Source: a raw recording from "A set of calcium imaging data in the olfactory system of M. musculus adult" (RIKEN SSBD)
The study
In vivo two-photon GCaMP imaging of sensory neurons, their axon terminals in olfactory bulb glomeruli, and mitral/tufted cells, comparing activity during nasal airflow (natural breathing, artificial sniffing or continuous flow) and during odors at several dilutions.

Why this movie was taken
It is one trial of a series with acetophenone or guaiacol under periodic or continuous airflow. Here the labels are read as acetophenone 1:100 with periodic airflow, one artificial sniff per 0.6 s. The signal is taken to be from mitral/tufted cell dendrites in glomeruli (inferred); the GCaMP variant is not recorded. Both panels show the same 509 x 24 µm strip, 0.66 µm per pixel. Top: fluorescence in gray, lightly smoothed. Bottom: dF/F against the mean of 47-52 s, blurred by 4 µm: black no change, red +30%, yellow +80%, white +150% or more, blue -25%, cyan -50%. The 207 frames are 0.106 s apart, each the mean of 3 scans, covering 47.0 to 68.8 s of a 76 s recording. Stimulus times are not recorded; odor onset at about 54 s is inferred from other trials, and its end is unknown. There is no breathing trace and no motion or bleaching correction. The narrow strip shows only part of any structure.

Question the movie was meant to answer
Does fluorescence along the strip change with the sniff cycle or around the inferred odor time, and if so where, in which direction and for how long?

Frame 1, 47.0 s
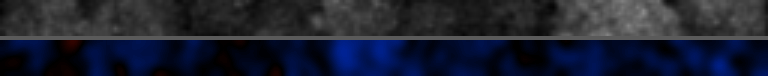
In the olfactory bulb, sensory neurons expressing the same odorant receptor send their axons into shared glomeruli, where they excite the apical dendrite tufts of mitral and tufted cells. Periglomerular and short-axon cells shape that input by inhibition. GCaMP reports calcium in what are taken to be the mitral/tufted tufts, so its brightness follows synaptic drive and spiking, smoothed by indicator kinetics. In other work, airflow alone drove sensory axons in about half of all glomeruli and mitral dendrites in about 80% (reviewed in PMC13116878), so each sniff can drive glomeruli without odor. The trial asks how acetophenone adds to, or suppresses, that 0.6 s rhythm.

The strip crosses several patches of neuropil about 30-90 µm wide, consistent with slices through glomeruli, separated by dimmer tissue. Their resting brightness differs, but that reflects indicator expression and focal depth as well as calcium, so the brightest patch need not be the most active.

The inferred odor onset is seconds away, and calcium is slightly below the baseline mean along most of the strip. The deficit is about 5% in most patches and reaches about 10% in one mid-strip patch, so no glomerulus is far from its mean. The tufts are probably between sniff-driven calcium peaks. Slow drift or a focus shift could also lower the signal a little, and only repeated cycles can decide.

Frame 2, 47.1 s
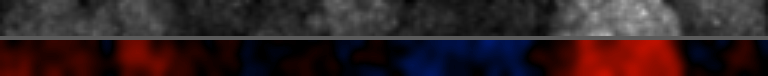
Calcium jumps in the tufts of one glomerulus, the patch with the brightest resting signal: within a single 0.1 s step it goes from slightly below baseline to about 20% above. The rise fills almost the whole patch and stops at its border, as expected when sister mitral and tufted dendrites share one excitatory input. A smaller patch near the opposite end rises more weakly, to about 10%, while the dim tissue beside the active glomerulus stays about 5% below baseline.

This selectivity argues against a change in overall illumination. The bright patch keeps its texture and moves sideways by no more than a fraction of a micrometre, so calcium entry is more likely than displacement, though one step cannot exclude a small focus shift. Well before the inferred odor onset, airflow-driven receptor input is the probable cause; the next cycles must show whether it repeats every 0.6 s.

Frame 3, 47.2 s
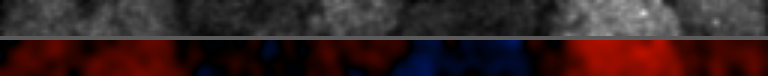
The brightest glomerulus has stopped climbing: its tufts hold at about 20% above baseline across the same territory. Most of its calcium rise therefore fell within the previous 0.1 s step. The plateau probably reflects a brief synchronous burst of receptor input, outlasted by dendritic calcium and GCaMP decay, although continuing input would look the same.

Other glomerular territory is joining more weakly. At the opposite end, the raised signal now spans a wider stretch of neuropil at roughly 7-10%, and the tissue just beyond the bright glomerulus moves from near baseline to about 8% above. In other work, glomeruli differ in latency within a sniff, with glutamate onset spread over more than 100 ms (PMC8059884), so this could be one airflow pulse reaching them with different delays. The weaker rises are small and need repetition.

The dim tissue on the other side stays slightly below baseline, so the increase is still selective. Inhibition there is possible, but no drop has been seen to support it.

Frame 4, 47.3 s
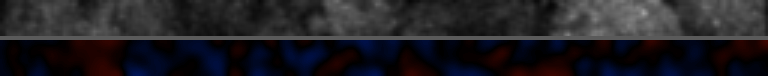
The tufts of the brightest glomerulus are in the falling half of their cycle, dropping from about 20% above baseline to about zero in 0.1 s, so the elevation lasted only about 0.2 s. That fits one sniff's worth of input. Baseline here is the mean over whole cycles and not a resting floor, so this is a loss of about one sixth of the fluorescence, on the way from a peak toward a trough. Calcium clearance with a fast GCaMP could plausibly do this, though the variant is not recorded.

The dim tissue beside this glomerulus rises at the same moment, from about 3% below baseline to about zero. Release from inhibition could do this, or a weak response at another phase of the sniff. Sideways movement is a poor explanation, because borders and puncta shift by no more than a fraction of a micrometre while brightness changes across the whole glomerulus.

The neuropil near the opposite end also falls back to within a few percent of baseline, as expected if one airflow pulse drove both. Repetition every 0.6 s is still needed, and so is a recording without sniff pulses, since breathing or pulse could also move the bulb rhythmically.

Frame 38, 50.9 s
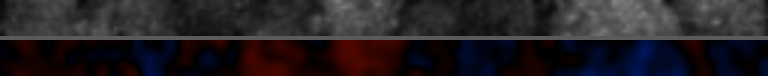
Airflow is driving the glomeruli rhythmically, with no lasting calcium change before the inferred odor onset. The brightest glomerulus has risen once every 0.6 s through six further cycles, from about 20% below its mean to 15-20% above, and has just fallen again to slightly below. A smaller glomerulus near the opposite end beats in time with it at about two thirds of the size, and the far-end neuropil more weakly.

The mid-strip glomerulus runs later and less regularly. In this last cycle it was near baseline when the brightest one rose, climbed about 0.1 s afterward to about 10% and is still about 7% up now that the other has fallen. This lag probably reflects different receptor latency or local inhibition, and it argues against a uniform brightness change. Dim tissue beside the brightest glomerulus swings only a few percent, roughly in opposite phase.

Motion is now an unlikely rival. Borders and puncta stay within a fraction of a micrometre, and the modulation fills glomeruli instead of following their edges. In companion trials of the same strip under continuous airflow, the 0.6 s rhythm is absent before the odor, so sniff pulses are needed to produce it.

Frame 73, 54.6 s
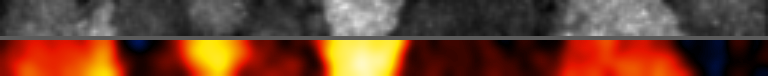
After keeping its airflow rhythm unchanged through six more sniffs, the bulb receives a strong excitatory volley, probably from the first sniff carrying acetophenone, although odor timing is still inferred. The mid-strip tufts go from baseline to just over 100%, more in their core, within one 0.1 s step. A small, previously inconspicuous glomerulus reaches about 70%, a narrow band beside the far-end glomerulus about 60%, and the far-end and brightest-at-rest glomeruli about 35%. The brightest one starts from a trough, and its ordinary sniff peaks in these seconds were only 13-24%.

The patch beside the far-end glomerulus, which had risen about 13% in the cycle just before, is only slightly up, as is the territory next to the mid-strip glomerulus, while the dim tissue and the neighbour beyond the brightest glomerulus stay near baseline. The first acetophenone input therefore differs from a scaled-up airflow response. The quiet patches could be inhibited, undriven or merely later in their cycle.

Motion cannot explain rises this large, filling several glomeruli whose borders stay in place. In companion acetophenone trials the volley comes at the same time under both periodic and continuous airflow, which favours odor over airflow as its cause. Whether it persists or follows each sniff is not yet visible.

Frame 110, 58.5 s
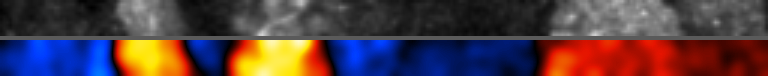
Acetophenone has sorted the glomeruli into those that adapt and those that follow every sniff. Within 0.1-0.2 s of the first rise the volley spread across all territories from the far end to the mid-strip glomerulus, to about 85-150%, and the brightest-at-rest glomerulus passed 120%. The far-end, small and mid-strip tufts then lost half their signal by about 55.3-55.7 s and sank below baseline by about 56.3-57 s. Two other territories and the brightest glomerulus instead pulse every 0.6 s.

The territory next to the mid-strip glomerulus still peaks above 90%, the one nearer the far end has eased from about 90 to 65%, and the brightest has adapted from about 130 to 60%. Their timing differs: in the current cycle the first and the brightest peak together, the one nearer the far end 0.1 s later, and the neighbour beyond the brightest later still, at only 10-15%.

The mid-strip and far-end tufts are now about 15-25% below baseline, with little sniff modulation. Receptor adaptation or lateral inhibition could cause this. In other work adapting and sniff-following glutamate inputs coexist in the bulb, adaptation grows with concentration, and suppressed tufts nearly always also lose glutamate input (PMC8059884), which makes weaker receptor drive a good candidate. These tufts do follow repeated sniffs of guaiacol in a companion trial, so their adaptation here is specific to the stimulus. Steady outlines argue against motion.

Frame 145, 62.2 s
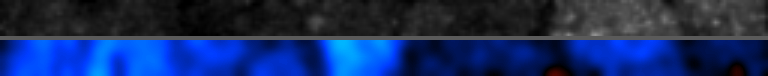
The odor-driven pulsing has stopped, probably because acetophenone ended at about 60.5 s, and the glomeruli now sit in a widespread low-calcium state. The sniff-following territories kept pulsing until about 60.4 s, the last of ten cycles, with final peaks of about 50-80%, then fell below baseline within about 0.5 s and are now 15-30% down. The small glomerulus, which had kept a faint sniff ripple, dropped at the same moment from about 5% to 20% below. The mid-strip glomerulus has sunk to about 35% below and the far end to about 25%.

The brightest-at-rest glomerulus fell furthest, to about 40% below baseline at 61.0 s, then took up a sniff rhythm again with weak peaks, the latest about 7% above baseline before the current trough near 33% below. Airflow drive is therefore returning to it while the odor-excited neighbours stay silent.

Receptor adaptation, reduced receptor input or inhibition outlasting the odor could each silence tonic firing in the tufts. The mid-strip deficit deepened as its active neighbours fell silent, so their lateral inhibition alone cannot sustain it. The poorly odor-driven neuropil beside it remains only about 5-8% below baseline, so uniform bleaching cannot explain the pattern, and borders and puncta stay in place.

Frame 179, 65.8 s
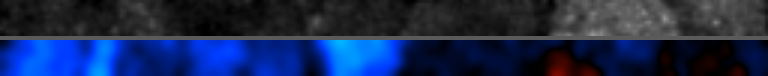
Airflow drives the brightest-at-rest glomerulus more strongly than before the odor, while the glomeruli that acetophenone excited stay suppressed. Its sniff peaks grew from about 20% to nearly 40% above baseline by 64.2 s and have held there, against 13-24% before the odor, with troughs still near 25% below. Full sniff-driven receptor input has evidently returned to it, and released inhibition or a recovering receptor response could explain the larger swing.

The mid-strip tufts stay about 35% below baseline and the far-end neuropil about 25% below, both with almost no sniff modulation. Their loss of modulation as well as brightness favours lasting inhibition or receptor adaptation over bleaching, and dim neuropil within a few percent of baseline supports this. The territory next to the mid-strip glomerulus keeps a faint rhythm, and the patch nearer the far end has begun to climb, from about 30% to 13-20% below.

The latest peak of the brightest glomerulus falls from about 37% above to 25% below baseline over 0.3 s, a decline suited to calcium clearance with a fast GCaMP. The adjoining neuropil brightens weakly as it falls, so it is out of phase. In companion trials under continuous airflow, this glomerulus stays about 40% below baseline without any rhythm after the odor, so the sniff pulses are what restore its activity.

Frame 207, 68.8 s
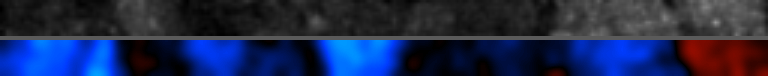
Recovery has started in some glomeruli and not in others. The sniff-following territory nearer the far end has climbed from about 15-20% below baseline back to about zero and beats weakly with the sniffs again. The neighbour beyond the brightest glomerulus has also returned to or slightly above baseline. The mid-strip and far-end tufts remain about 33% and 26% below baseline without clear modulation, more than 11 s after they first fell below it.

Two neighbouring glomeruli move in opposite directions within one sniff cycle. Calcium in the brightest-at-rest tufts falls from near baseline to about 30% below over 0.2 s, then starts to recover, while the glomerulus beside it climbs to about 13% above and is still rising in the last frame. This offset recurs through these seconds: the neighbour's small peaks come about 0.17 s before those of the brightest glomerulus, whereas before the odor they came slightly after. The brightest glomerulus is also losing its enlarged swing, with peaks down from about 30% to 15%.

Different receptor latencies could produce the offset, and local inhibition between the two could sharpen it; neither is shown directly. It reappears in a repeat trial, and puncta stay in place, which weighs against motion. Bleaching cannot cause the lasting depression, because other neuropil in the same strip has regained its baseline.

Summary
Glomerular tufts, taken to be mitral/tufted dendrites, receive receptor input driven by airflow and odor, shaped by local inhibition. From 47 to 54.5 s, every sniff modulated several glomeruli: the brightest-at-rest one by about 39% peak to peak, a smaller one by 25%, and the mid-strip one less regularly, about 0.1 s later. At 54.6-54.8 s a volley lifted mid-strip tufts to about 150% or more (the top of the scale) and most other glomeruli to about 85-140%. The responses then split. Far-end, small and mid-strip tufts adapted, crossing below baseline by about 56-57 s. The brightest glomerulus and two territories pulsed with each sniff, ten times, until about 60.4 s. When pulsing stopped, odor-excited glomeruli fell below baseline. The brightest glomerulus soon resumed its sniff rhythm with a larger swing, about 60% at 62.5-65.7 s. By 68.8 s one sniff-following territory had recovered to baseline, while mid-strip and far-end tufts stayed about 33% and 26% below.

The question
Yes to both parts. Fluorescence follows the sniff cycle at 0.60 s before the odor, in phase across most glomeruli but with local lags. The rhythm repeats in a second acetophenone trial with the same pattern and is absent before the odor in two trials under continuous airflow. Sideways motion stays at a fraction of a micrometre, and the falls suit a fast GCaMP, so motion is not a serious rival, though small focus shifts were not measured directly.

Around the inferred odor time there is a first increase at 54.6 s, lasting about 1.3-2.2 s in adapting glomeruli and about 6 s, in sniff-locked pulses, in the others. A decrease follows, lasting over 11 s in mid-strip and far-end tufts. Acetophenone is the probable cause, present from about 54.5 to 60.5 s: the timing is the same under both airflow types, and guaiacol recruits a different pattern. Stimulus times remain unrecorded.

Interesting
1. One odor gives both adapting and sniff-following glomeruli. The small glomerulus peaks near 130%, is back near baseline by 56 s, and keeps only a ripple of about 13% until 60.4 s. The far-end and mid-strip tufts, which adapt here, follow every sniff of guaiacol. Receptor adaptation to strong odor or feedforward inhibition could do this; in other work glutamate input itself adapts, more at higher concentration (PMC8059884). Confidence in the pattern is high, in the mechanism low. Test: image receptor terminals alongside tufts across acetophenone dilutions, with GABA receptors blocked.

2. The deficits deepen as pulsing stops near 60.5 s, most clearly in the small glomerulus, from about 5% to 20% below, so the step probably marks odor offset. Bleaching is excluded as the main cause, because poorly driven neuropil returns to baseline. Loss of tonic drive is plausible. Confidence that it is physiological is high. Test: vary odor duration with recorded valve times, and compare receptor terminals with tufts after the odor.

3. After the odor, the brightest glomerulus swings more with each sniff than before, and its neighbour shifts from beating nearly with it to peaking about 0.17 s earlier; both recur in the repeat trial. Changed receptor latency or lateral inhibition could explain this. Confidence in the shift is moderate, because the neighbour's rhythm is small. Test: average many flow-aligned cycles before and after odor while silencing short-axon cells.

